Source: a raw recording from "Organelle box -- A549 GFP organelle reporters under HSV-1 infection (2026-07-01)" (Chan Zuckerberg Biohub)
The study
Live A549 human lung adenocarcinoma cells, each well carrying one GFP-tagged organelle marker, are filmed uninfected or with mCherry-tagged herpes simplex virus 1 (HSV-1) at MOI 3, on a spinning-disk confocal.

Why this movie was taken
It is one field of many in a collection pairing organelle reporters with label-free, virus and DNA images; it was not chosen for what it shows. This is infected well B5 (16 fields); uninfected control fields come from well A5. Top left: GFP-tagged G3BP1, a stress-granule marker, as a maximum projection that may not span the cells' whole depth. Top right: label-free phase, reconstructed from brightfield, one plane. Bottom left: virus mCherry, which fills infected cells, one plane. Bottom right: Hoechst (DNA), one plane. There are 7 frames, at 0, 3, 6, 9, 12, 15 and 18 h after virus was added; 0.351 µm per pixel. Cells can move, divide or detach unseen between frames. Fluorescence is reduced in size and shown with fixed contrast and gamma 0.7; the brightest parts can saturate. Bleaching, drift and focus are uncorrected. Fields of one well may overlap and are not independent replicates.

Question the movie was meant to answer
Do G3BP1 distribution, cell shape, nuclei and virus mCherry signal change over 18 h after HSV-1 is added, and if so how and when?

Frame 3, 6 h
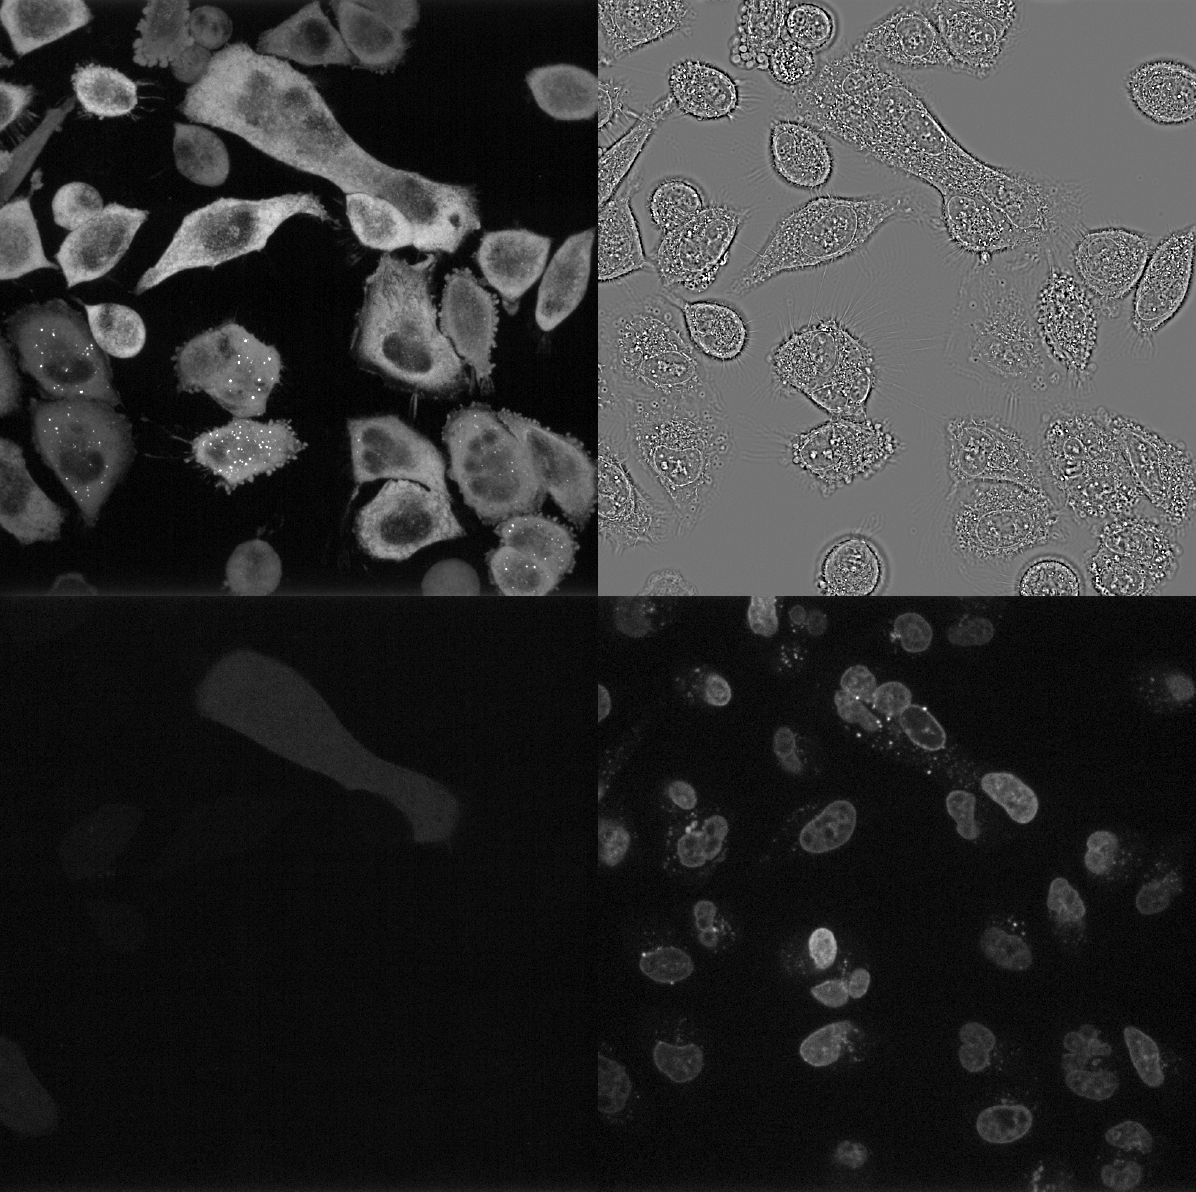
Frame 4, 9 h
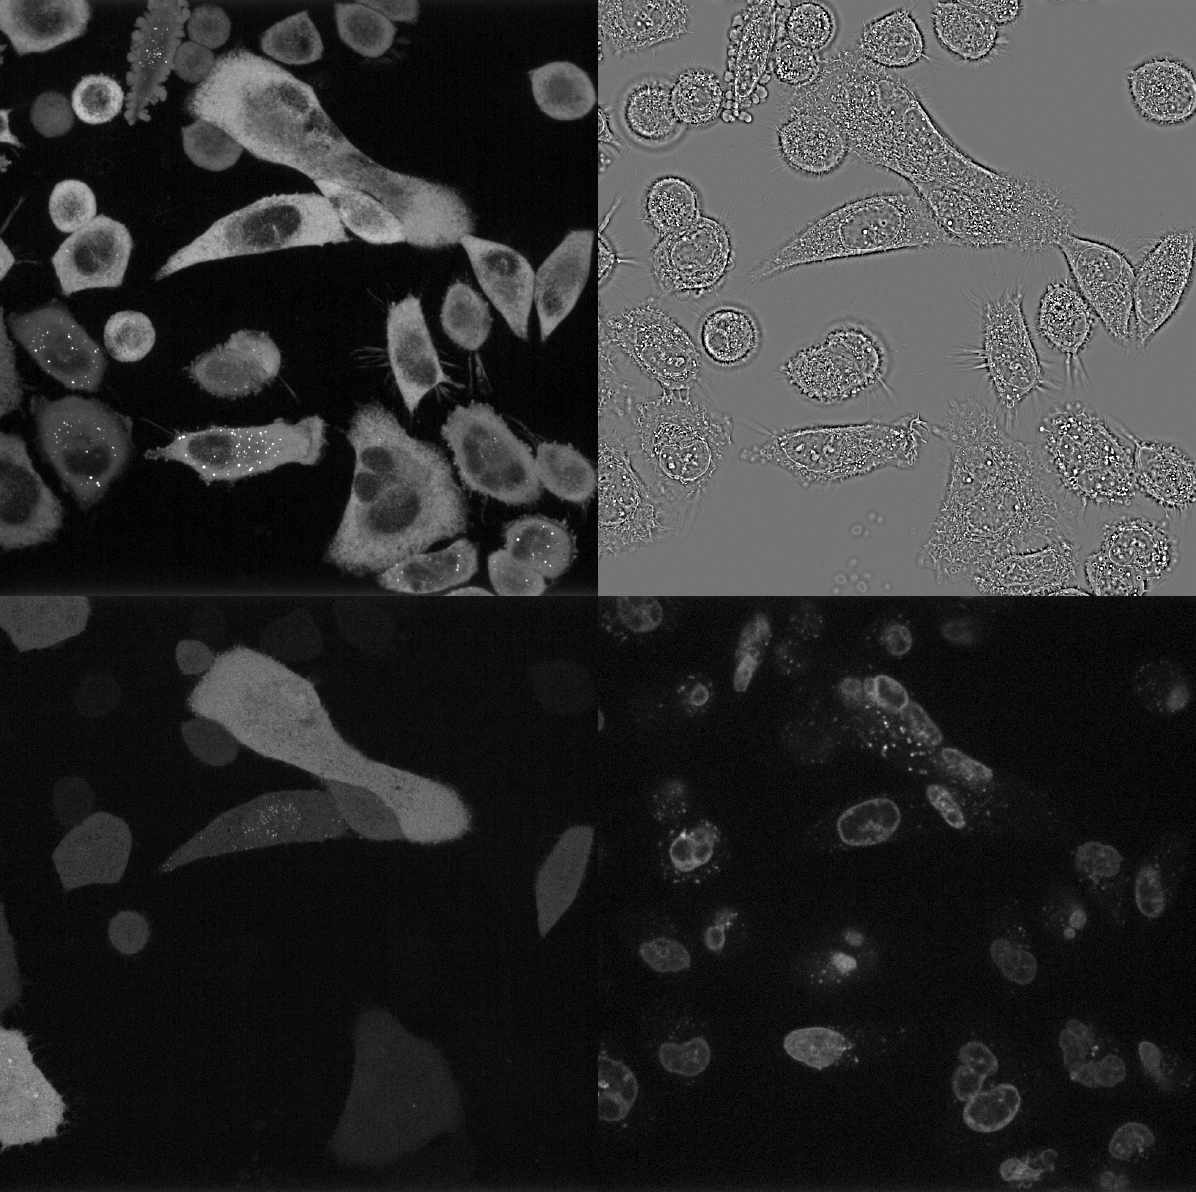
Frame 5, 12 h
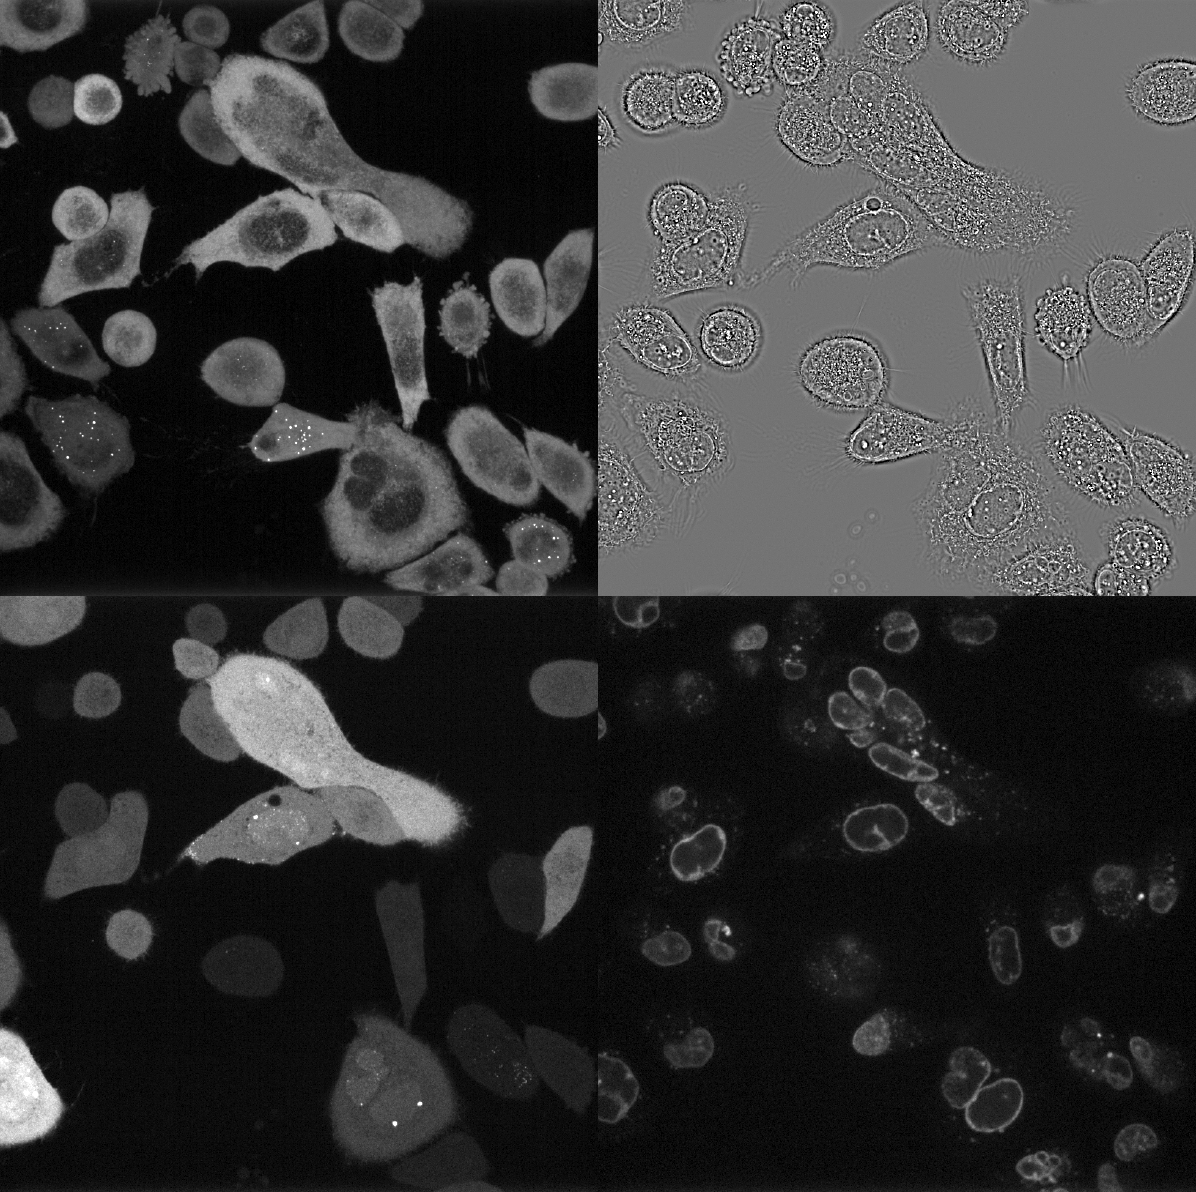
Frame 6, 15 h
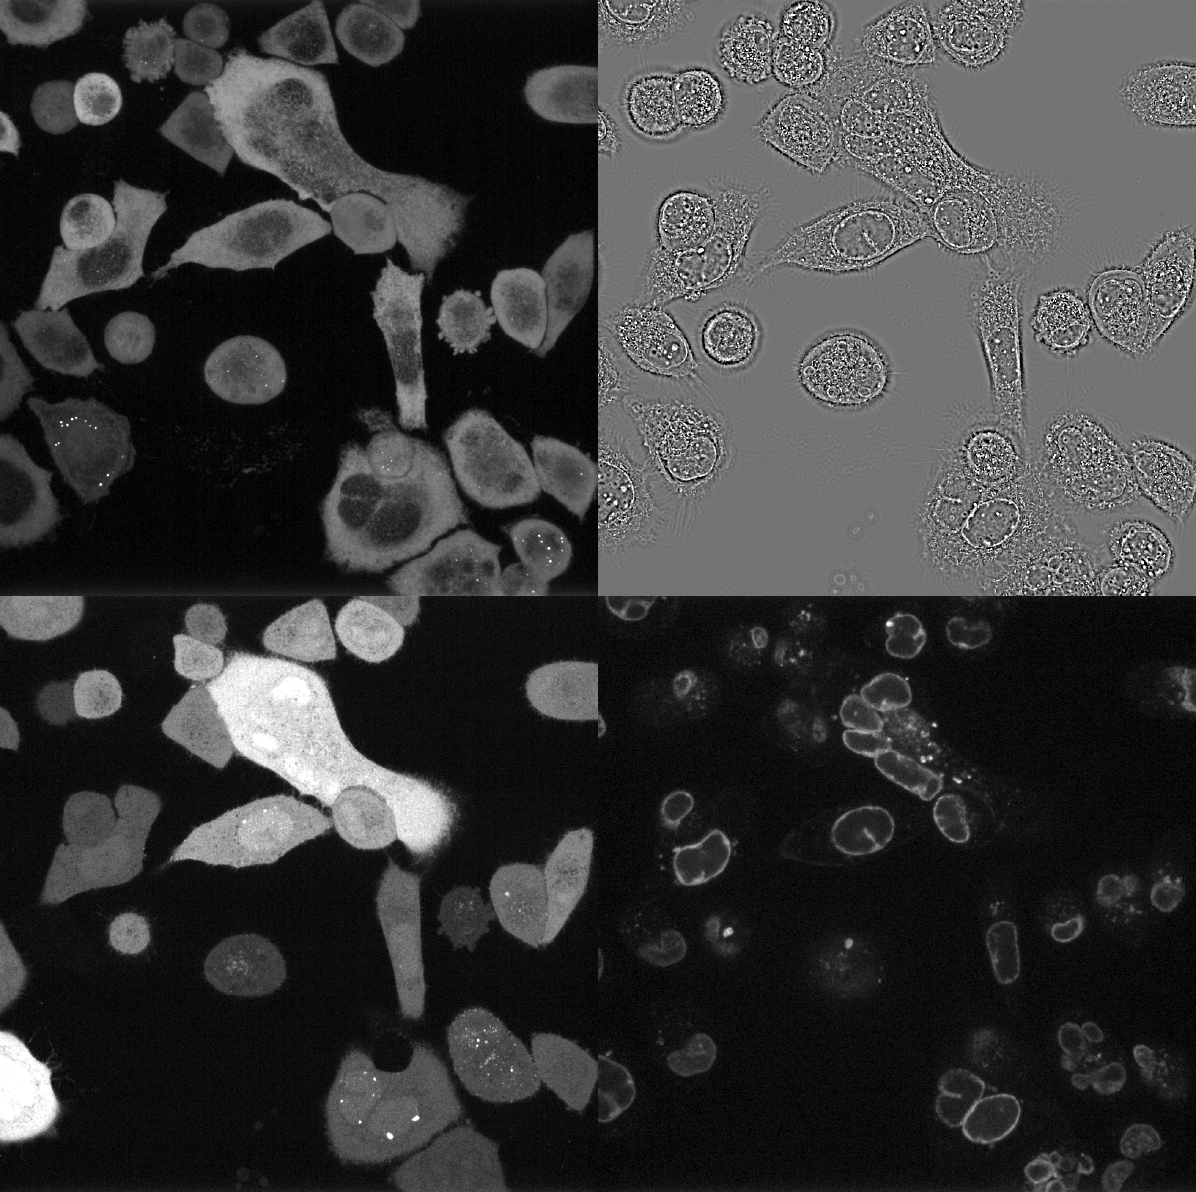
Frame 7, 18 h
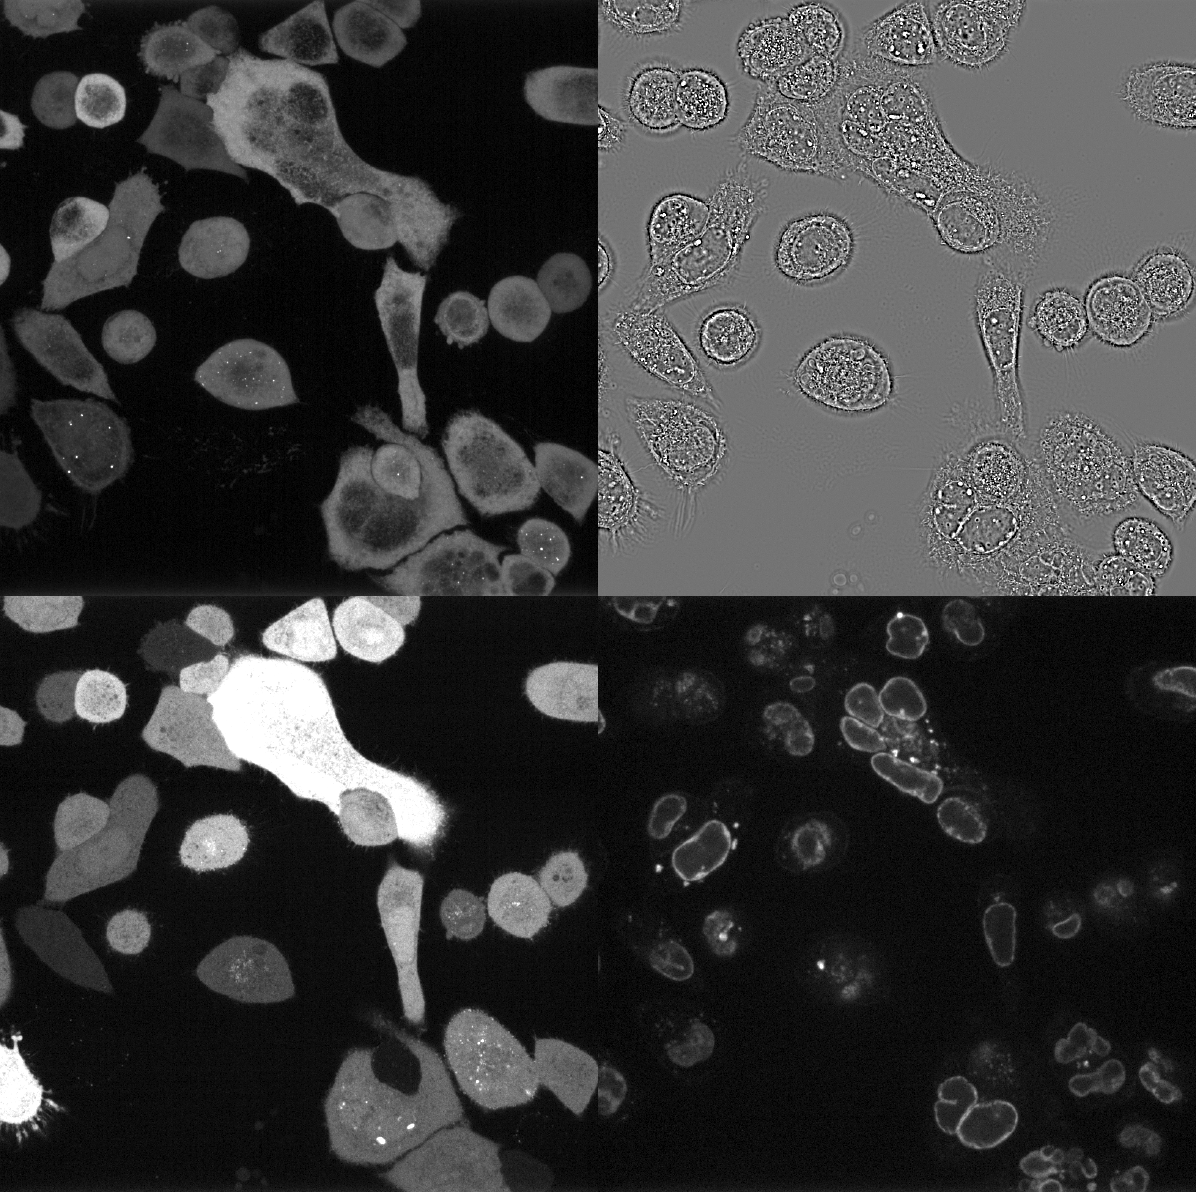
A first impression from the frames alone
A granule-bearing, virus-dark cell contacts a syncytium, then lodges in or on it for hours without fusing. Seen: the dotted cell crawls to the syncytium by 12 h, is round within the syncytium's outline at 15 h, and is still there at 18 h. It remains a dark notch in the single-plane mCherry image, so the cytoplasms have not mixed although this syncytium has already formed by apparent fusion. Inference: it may resist fusion, for example through absent receptor or altered membrane state, or it may be entering a cell-in-cell arrangement resembling entosis, driven by detachment. A round cell simply lying in a dent of its neighbour is the plain alternative. Its foci have mostly faded by 15 h although it stays dark, so this is also an exception to granule loss at viral onset.

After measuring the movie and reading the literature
Unfused cell presses into a virus-filled giant cell
One cell moved against a herpes-infected cell with several nuclei, rounded up and was largely surrounded by it in the single imaged slice at 15 and 18 hours, yet their contents did not visibly mix; whether it was inside, above or beside that cell is unknown.

First, what could not be tested: no z-stack of the contact, no membrane or receptor staining, and 3 h gaps. Whether the cell was inside, above or beside the syncytium, and why it did not fuse, is unknown.

What is seen is one cell in one movie. A cell rich in G3BP1 foci approaches two cells that by 9 h have apparently fused, touches them at 12 h, and at 15 and 18 h a round cell with a few residual foci fills a notch in their upper edge. Identity across 12-15 h is inferred.

The cytoplasms have not visibly mixed. The cell's mCherry excess is 2.7% of the syncytium's at 15 h and 9.0% at 18 h. That late rise counts against calling it fully dark. It is flat across the cell, unlike stray light at the free edge, which fades within about 6-10 pixels. Late viral expression, syncytium above or below, or slow mixing remain possible.

The cell displaces the syncytium in the mCherry slice, so a projection did not create the notch. The apparent position inside the outline in GFP, however, is a maximum projection, which would look the same for a cell lying partly above. Enclosure grows from 0.50 to 0.78 of a ring, or 0.69 to 0.89 by rays. This favours entry and counts against simple contact. Against entry, the upper left stays dim or open, no vacuole or crescent nucleus appears, the footprint hardly changes, and the cell's nucleus is out of focus.

In other fields, 6 further hand-picked pairs also stay separate: 5 in B_5_11 and 1 in B_5_15, with none convincing in B_5_4. In total 0 of 7 visibly mixed. They were chosen for contrast, all from one well, and my automatic count of all contacts failed, so no fusion rate can be stated. Controls have no mCherry and cannot be tested this way.

Foci fall from 28 to 5 between 12 and 15 h. A nearby cell away from the syncytium also loses foci as its mCherry appears, then its count rises again, so the claimed exception is not supported.

The best reading is a rounding cell pressing into or overlapping an infected syncytium without fusing. Entosis-like entry and special resistance are possible but unneeded. There is no source paper. The nearest work opened is PMC5624876, on proven entosis without virus; what is new here is only the sighting beside an HSV-1 syncytium.

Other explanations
1. Entosis-like partial entry, about 10%. For: rounding, enclosure 0.50 to 0.78 (0.69 to 0.89), the arm across the top. Against: dim or open upper left, no vacuole halo, no crescent syncytial nucleus, footprint stable (2351 to 2203 px); the B_5_11 inner cell becomes a spindle along its neighbour. Needs a z-stack, which cannot be run.
2. A special resistance to fusion, such as missing or virus-lowered receptor, about 10%. For: it stays separate beside a body that apparently fused. Against: 6 other hand-picked pairs also stay separate. Needs receptor staining; cannot be run.
3. Wrong cell after the 12-15 h gap, about 3%. Against: residual foci, no competing cell.
4. Fused with slow or partial mixing, about 1%. For: the in-cell excess rises from 2.7% to 9.0%. Against: sharp border and the flat profile.
5. Imaging artefact, about 1%. Against: the same cell in GFP, phase and mCherry; syncytium body unsaturated.

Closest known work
Nearest: PMC5624876 (opened, passages): entosis stages in attached A431 and MCF7 cells; the first stage is a round inner cell of normal suspended size. Same: a round live cell in a neighbour of the same line. Differs: full coverage by the outer membrane shown there, no virus. Left as new here: only the sighting of an unfused cell largely ringed, in one plane, by an HSV-1 syncytium.
PMC5505699 (opened, passages): mitotic rounding drives entosis, partial and complete forms. Differs: no virus, proven internalisation.
PMC10907354 (opened, passages): review; crescent outer nucleus and large vacuole as entosis signs, neither seen here.
PMC10950026 (opened, few hits; abstract used): HSV-1 gD lowers nectin1 and excludes superinfection; a lead for rival 2, not a test.
PMC13556964 (opened, passages): review of syncytium-forming HSV-1; no entosis passage found.
PMC8976915 (opened, passages): G3BP1 granules in uninfected bystander cells in calicivirus infection; different virus, no contact event.
PMC4810564 (abstract only): gD-independent superinfection exclusion.
Ten searches gave no report of HSV-1 syncytia enclosing an unfused cell; a word search of open papers cannot show there is none.

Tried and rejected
An automatic count of contacts with unequal mCherry, meant to give a denominator, failed: its outlines also follow single-cell edges and bright viral foci, so its 15-19 per field at 18 h are not used. Fusion events were not counted. Notch area by threshold failed because it joined the background. The first background box overlapped a dim cell and was replaced. The 12 h footprint in a check (7998 px) merges with other cells and is not used. Ray hits at B_5_15 (98,326) and main 18 h (54,206) are plain side contacts. The 'exception to granule loss at viral onset' is not supported: the round cell above, not touching the syncytium, falls 31, 17, 9 foci at 6-12 h as its mCherry rises 11, 13, 45, then counts 15 and 25 at 15 and 18 h as mCherry rises further. So the link between foci and viral onset is itself unclear, and loss in our cell may reflect rounding, depth or onset.

